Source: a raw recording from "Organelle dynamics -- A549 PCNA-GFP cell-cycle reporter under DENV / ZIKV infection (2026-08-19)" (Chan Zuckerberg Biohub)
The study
Live A549 human lung adenocarcinoma cells, endogenously tagged with PCNA-GFP, were left uninfected (well B2) or infected at MOI 5 with Dengue (B3) or Zika virus (B4), 25 fields per condition, 70,000 cells seeded per well. They were imaged in 3D on the mantis label-free and light-sheet microscope.

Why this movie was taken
It is one Zika field (well B4) of a collection that follows a cell-cycle reporter with and without infection; it was not chosen for what it shows and may be uneventful. Left: PCNA-GFP (white), which marks DNA replication foci in S phase. Right: label-free phase of the same field, one plane. 67 frames, 30 min apart, 5 to 38 h after infection; 0.227 µm per pixel. Fluorescence is a projection that may not span the full cell depth, reduced in size, with gamma 0.55 and fixed contrast; the brightest parts can saturate. Bleaching, drift and focus are uncorrected. No channel reports which cells are infected. Fields of one well can overlap, so they are not independent replicates.

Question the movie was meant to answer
How, if at all, do the PCNA signal, cell-cycle behaviour and cell appearance change over time in a Zika-exposed culture, compared with uninfected and Dengue fields?

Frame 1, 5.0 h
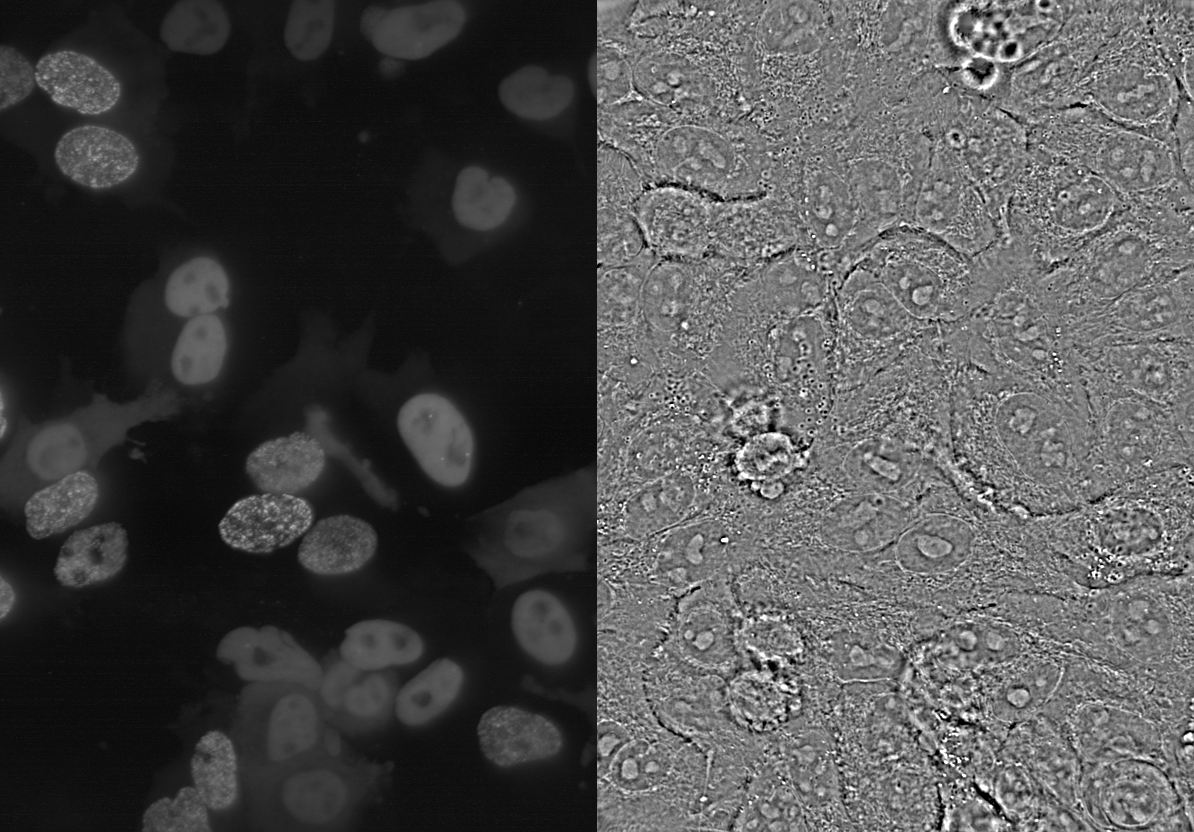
These A549 cells form a nearly confluent, asynchronously cycling epithelial layer. PCNA is the sliding clamp that holds DNA polymerase on its template, so the tagged protein is diffuse in G1 and G2 nuclei, gathers into foci where DNA is being copied in S phase, and spreads through the cell when the nuclear envelope breaks down at mitosis. Zika replicates its RNA on ER membranes in the cytoplasm, so any effect on PCNA would be indirect, through host stress, innate signalling, cell-cycle arrest or death.

At 5 h the culture is still replicating DNA. Roughly a dozen nuclei carry many fine foci, a pattern typical of early to mid S phase, and the central trio differ in focus brightness, so they are probably at different points in S. Other nuclei are smooth with dark nucleolar holes, which fits G1 or G2 without distinguishing them. Several cells also hold PCNA in the cytoplasm. Many nuclei visible in phase have little or no PCNA-GFP, probably because tag expression varies, though limited projection depth could contribute.

Most cells are flat with intact nuclei and clear nucleoli. Two pairs of granular round bodies touch side by side like newly divided, blebbing daughters. A refractile cluster near the upper edge looks like a dead cell or debris, but this early it cannot be assigned to Zika.

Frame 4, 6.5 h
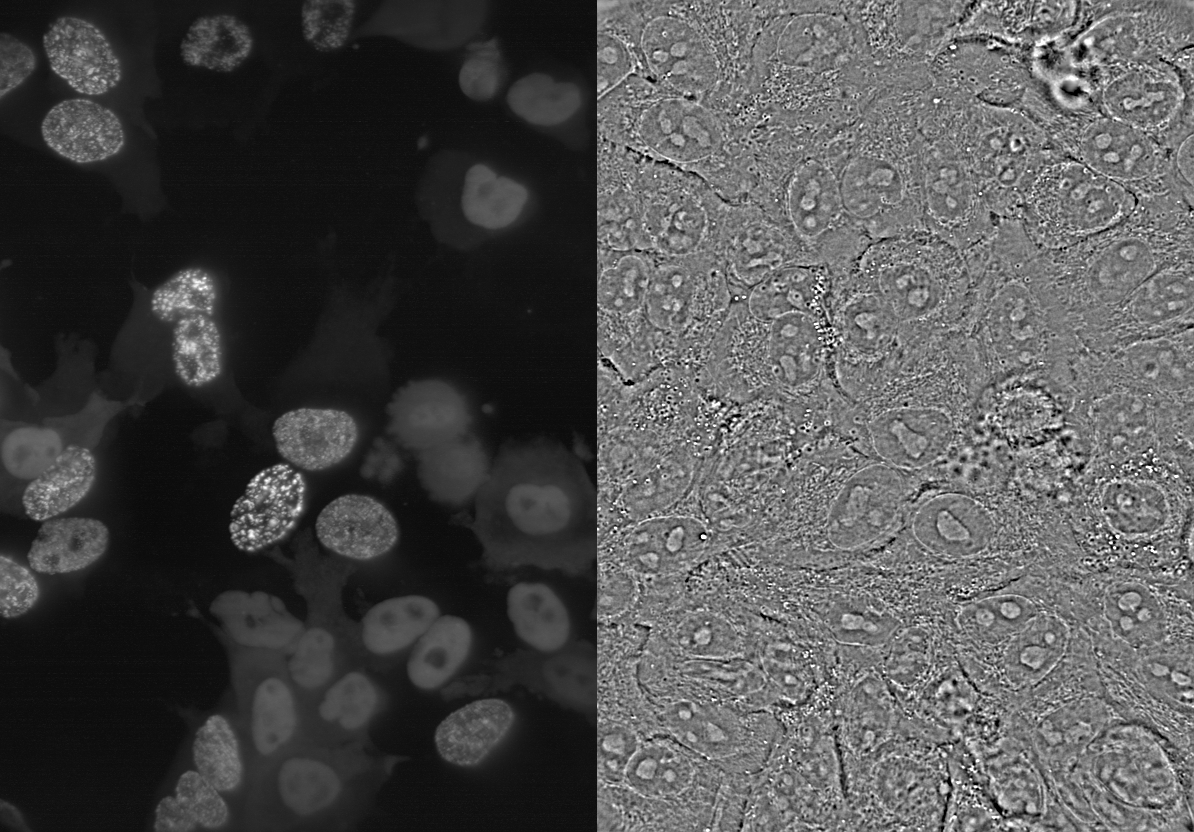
The layer is still cycling, and this interval shows both entry into S phase and a mitosis. The large smooth nucleus right of the central trio was in G2: by 6.0 h its cell has rounded and PCNA fills it evenly, as expected once the nuclear envelope breaks down, and by 6.5 h it has split into two blebbing daughters. The touching pair of smooth nuclei above the trio was in G1. Both are smooth until 6.0 h, then fill with bright foci together as PCNA loads at replication sites, so they are probably sisters or share one cytoplasm. Two nuclei along the upper edge start slightly earlier. The brightest trio nucleus gains coarser foci as it moves further through S.

The two pairs of granular round bodies flatten back into the layer by about 6.0 h, as new daughters do. The refractile cluster near the upper edge persists with lobed, PCNA-positive fragments over it, which fits a cell that was already dead or dying. Nothing here indicates a Zika-induced arrest yet.

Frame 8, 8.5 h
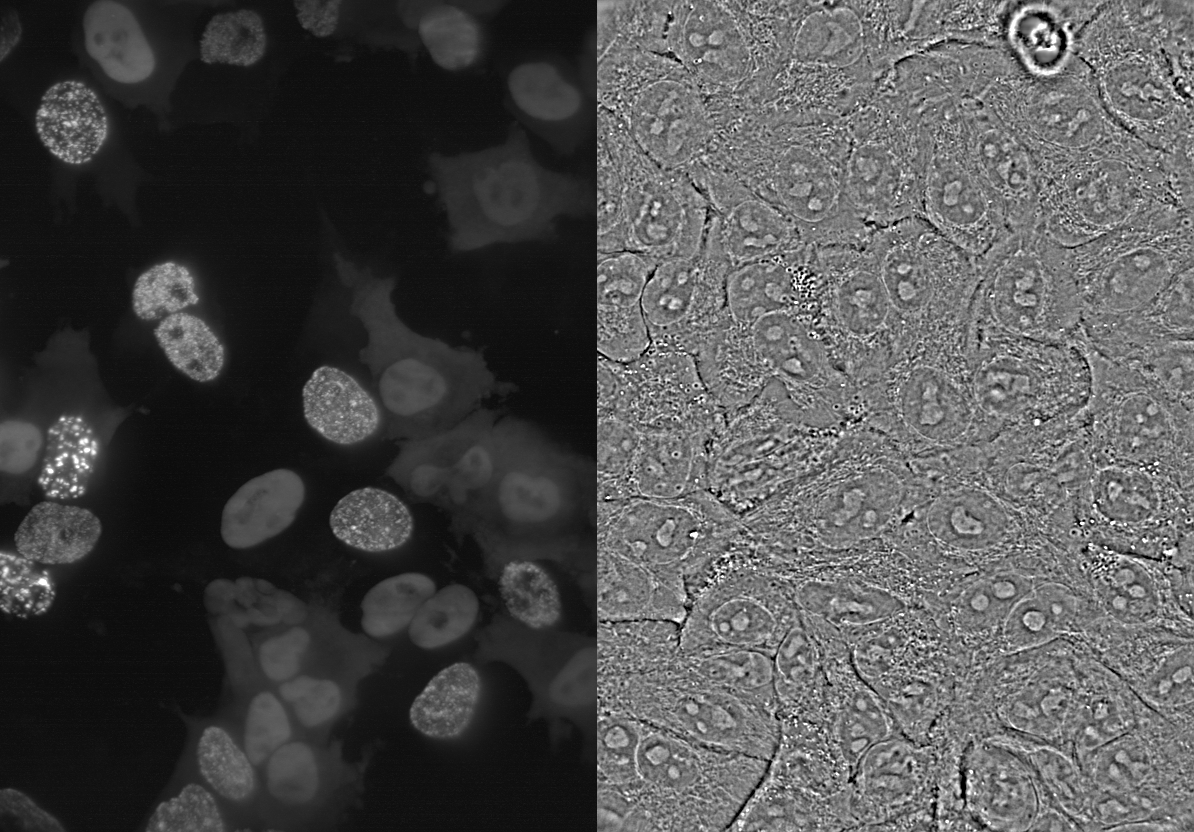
Cells are now finishing S phase, so replication here runs to completion and is not frozen. The brightest trio nucleus packs PCNA into large, sparse clusters at 7.0 h, the late-S pattern known for late-replicating heterochromatin. By 7.5 h only a few spots remain, mostly near its rim, and by 8.5 h it is smooth: the clamps have unloaded and the cell is in G2. An upper-left nucleus follows the same path. Two left-edge nuclei reach the coarse late-S stage, while a smooth nucleus at the right, beside a lower pair of touching smooth nuclei, gains foci by 7.5 h, so G1 cells still start replicating.

An upper-right interphase cell abruptly loses its PCNA gradient. Between 7.0 and 8.0 h its nuclear signal more than halves while its cytoplasmic signal nearly doubles, taking the ratio from about 6.5 to 1.6, yet the cell stays flat with an outlined nucleus. This is not mitosis; a transient rupture of the nuclear envelope, known in other cells (PMC8657813), would explain it, but nothing here marks the envelope.

The new daughters flatten and rebuild nuclei by 7.5 h, although PCNA remains substantially cytoplasmic. The lower daughter's nucleus is folded or lobed, perhaps from imperfect segregation or reassembly; one example does not implicate Zika. There is still no sign of arrest across the field.

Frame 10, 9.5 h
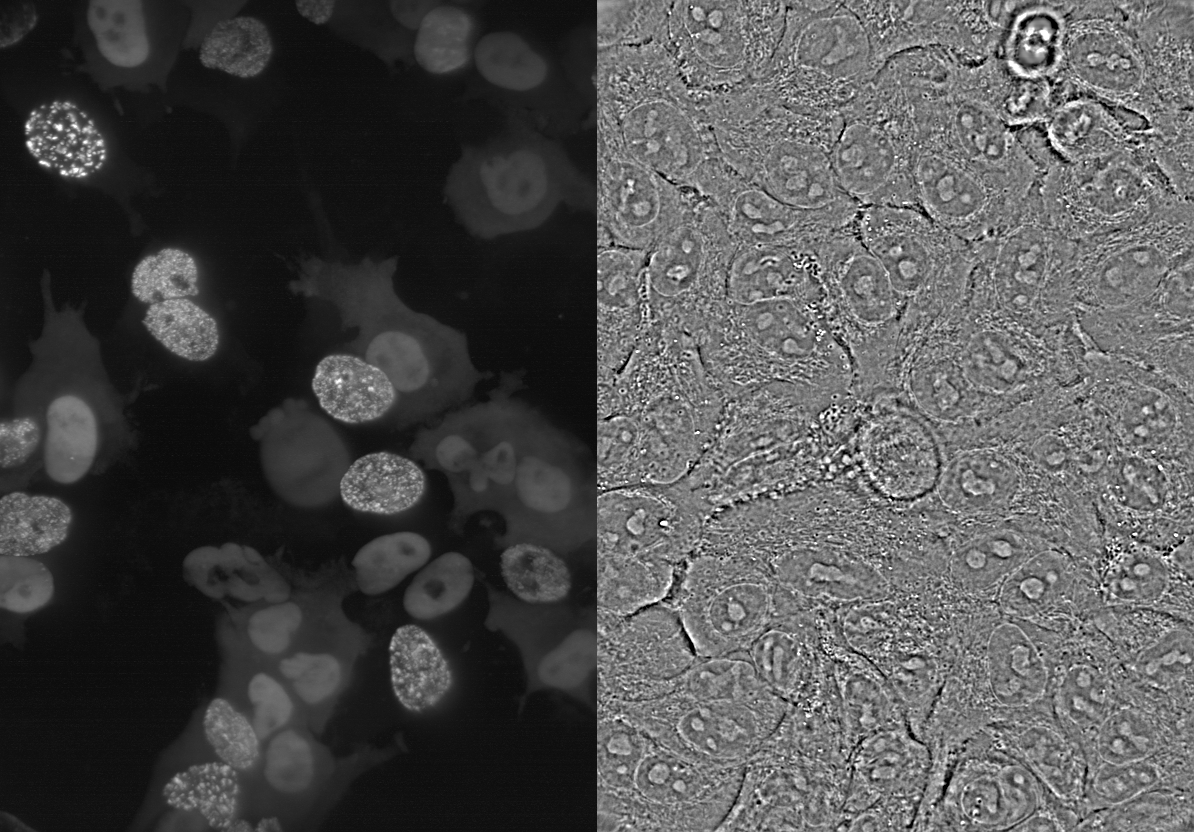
The cell that left S phase by 8.5 h has now entered mitosis. Between 9.0 and 9.5 h its smooth nucleus disappears, the cell rounds up with small blebs, and PCNA spreads evenly and faintly through it, as expected when nuclear envelope breakdown dilutes a nuclear protein into the whole cell. Nucleoli are no longer evident in phase. G2 therefore lasted only about 1 to 2 h, so this cell met no lasting G2 arrest.

Two late-S nuclei at the left edge also finish replication, one by 9.0 h and the other by 9.5 h. Each loses its coarse foci within a single 30 min step, suggesting rapid clamp unloading once the last replicons finish. The upper-left nucleus is moving into the sparse, large-cluster late-S pattern. A neighbouring smooth left-edge nucleus acquires foci by 9.5 h, probably entering S.

Refractile bodies appear beside the presumed dead cell; they could be rounding or dying cells, and their infection status is unknown.

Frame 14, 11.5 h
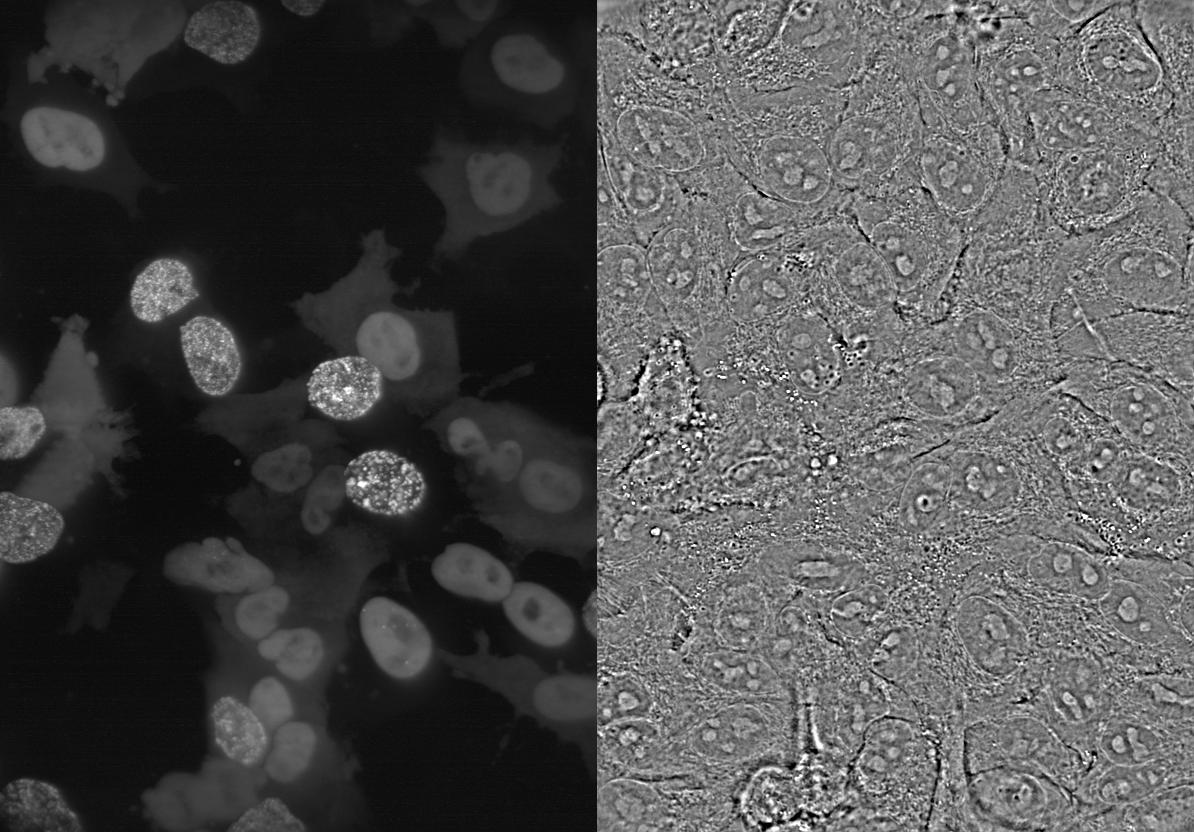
The culture is still completing S phase and dividing. The central mitotic cell splits by 10.0 h, so rounding through cytokinesis took about an hour or less. Its daughters spread while PCNA re-enters dim, indented nuclei between 10.5 and 11.5 h, reflecting envelope reassembly and renewed nuclear import. A smooth left-edge nucleus, probably one that recently finished S, loses its boundary as the cell rounds by 10.5 h; two daughters are present at 11.0 h.

Replication ends in the upper-left nucleus by 10.5 h. The lower-right nucleus coarsens to large clusters at 11.0 h and is nearly smooth at 11.5 h as its clamps unload, while the two remaining bright central nuclei develop larger foci. A bottom-edge nucleus sheds its late-S clusters by 10.5 h and has lost its outline by 11.5 h, so it probably reached mitosis after about an hour in G2. The upper-left-edge cell also loses its nuclear outline and blebs, probably in mitosis; death is not excluded in either.

The bodies beside the presumed dead cell lose their refractility by 10.0 h, so they were probably cells that had briefly rounded, not dying ones. No field-wide Zika arrest is evident.

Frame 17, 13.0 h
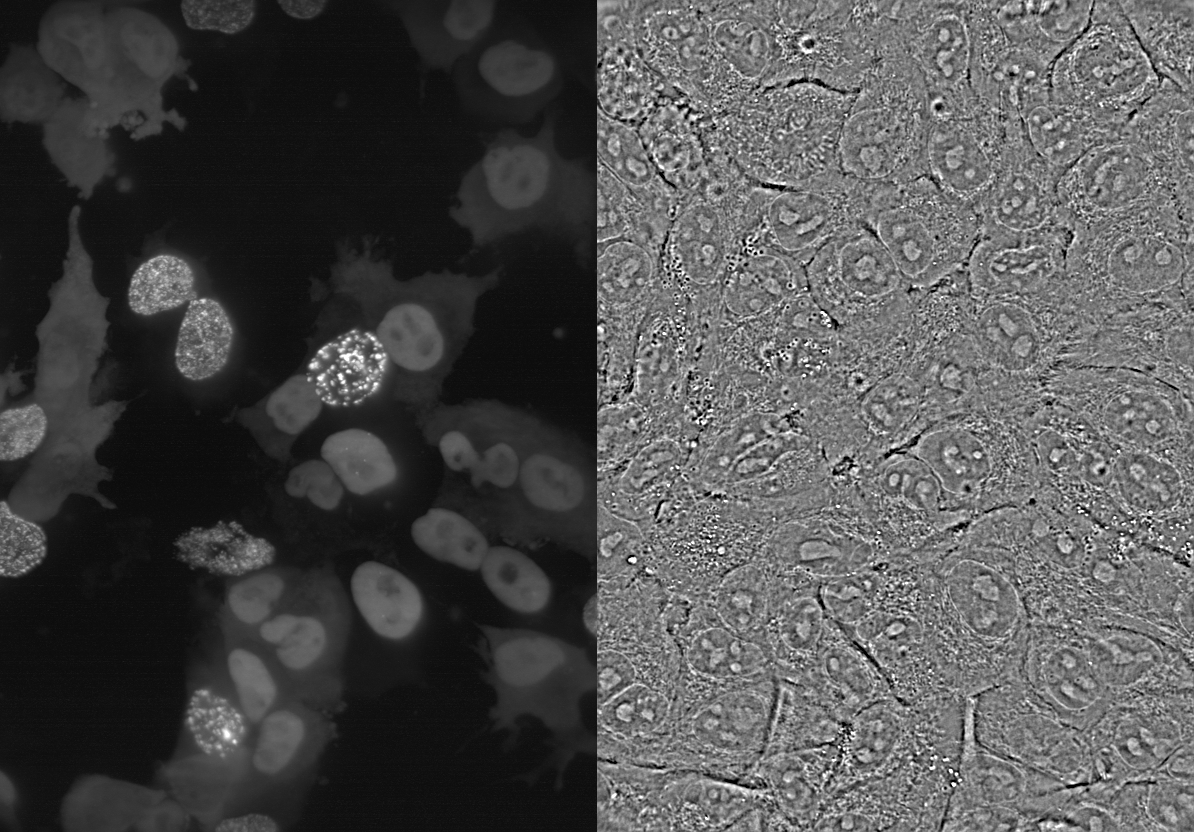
Cells here are still starting S phase, finishing it and dividing, so the cycle keeps turning at 13 h. The lower bright central nucleus completes replication: its coarse PCNA clusters thin out at 12.0 h, and by 12.5 h only a few spots remain, mainly near one rim, as the last clamps unload. The upper one, and a bright nucleus in the lower-left group, shift to larger clusters, probably moving into late S. Meanwhile a smooth, irregularly lobed nucleus below centre acquires foci at 12.0 h and keeps them, so its abnormal outline has not prevented S-phase entry.

The upper-left cell that finished S by 10.5 h rounds at 12.0 h and has divided by 12.5 h, making its G2 about 1 to 1.5 h. The blebbing cell above it now contains two re-formed nuclei, and the bottom-edge cell has flattened; this settles the former as mitosis and makes death less likely in the latter. Zika-induced arrest or death is still not evident.

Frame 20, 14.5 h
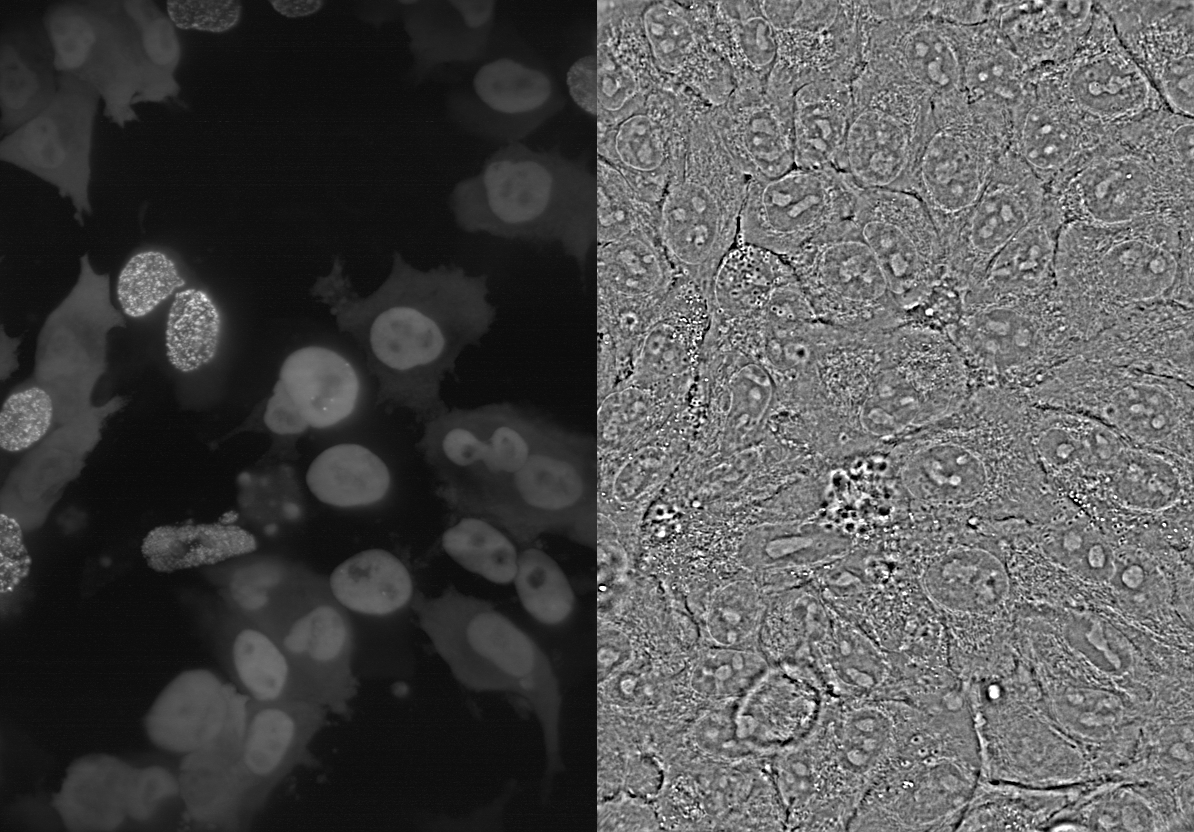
The field now contains its first convincing cell death. The cell with a dim, lobed nucleus touching the lower central nucleus, probably a daughter of the 10 h division, breaks up by 13.5 h: its nucleus gives way to faint PCNA globules while phase shows a refractile, blebbing body, condensed by 14.5 h into a cluster of vesicles. The speed and fragmentation suggest apoptosis. A faulty mitosis or Zika could be the trigger, but one death cannot separate them.

Its neighbours keep cycling. The upper central nucleus loses nearly all its late-S clusters by 13.5 h, though a few spots persist at 14.5 h, perhaps the last replicons. The lower-left nucleus is smooth by 14.0 h and its cell has rounded with PCNA dispersed by 14.5 h, so its G2 lasted an hour or less. The irregular S-phase nucleus extends a bud that looks separate by 14.0 h and carries foci, possibly a replicating micronucleus.

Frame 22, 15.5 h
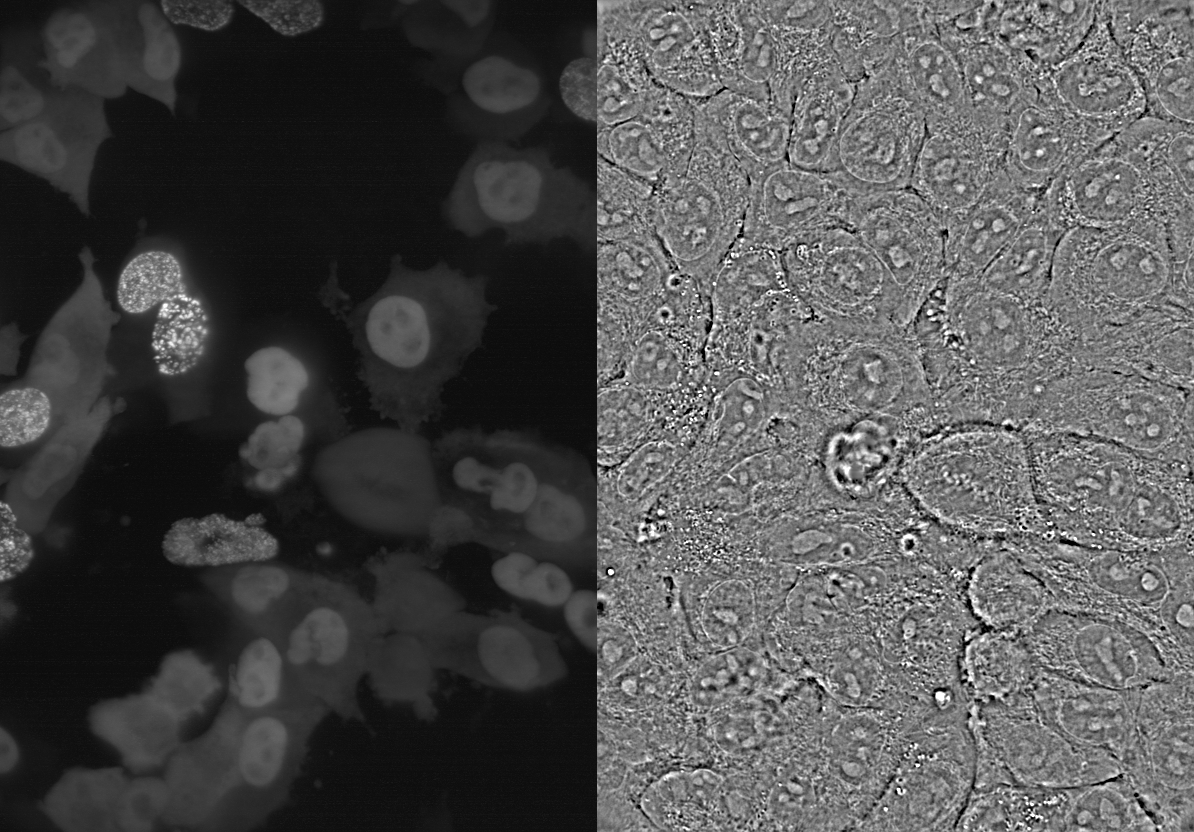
Three cells move through mitosis in this hour, so late G2 cells are still crossing the G2/M boundary at 15.5 h. The smooth lower-right nucleus that shed its late-S clusters at 11.5 h is gone by 15.0 h: its cell is round, and dispersed PCNA leaves a dark band, probably the metaphase plate excluding it. Two daughters are present by 15.5 h. The lower central nucleus, which had only a few spots left at 12.5 h, is intact at 15.0 h but dissolved by 15.5 h, with a plate-like row of chromosomes in phase. Both spent roughly 3 h in G2, longer than the 1 to 2 h seen earlier. The rounded lower-left cell divides by 15.0 h, and its daughters are blebbing and spreading.

The upper central nucleus loses its last spots by 15.5 h, completing S. In the touching S-phase pair the lower nucleus coarsens toward late S ahead of its partner.

The dim nucleus beside the upper central one, probably the dead cell's sister, is overlain by that cell's refractile, PCNA-positive fragments at 15.5 h. The overlap hides its own condition, so a second death cannot be read from it.

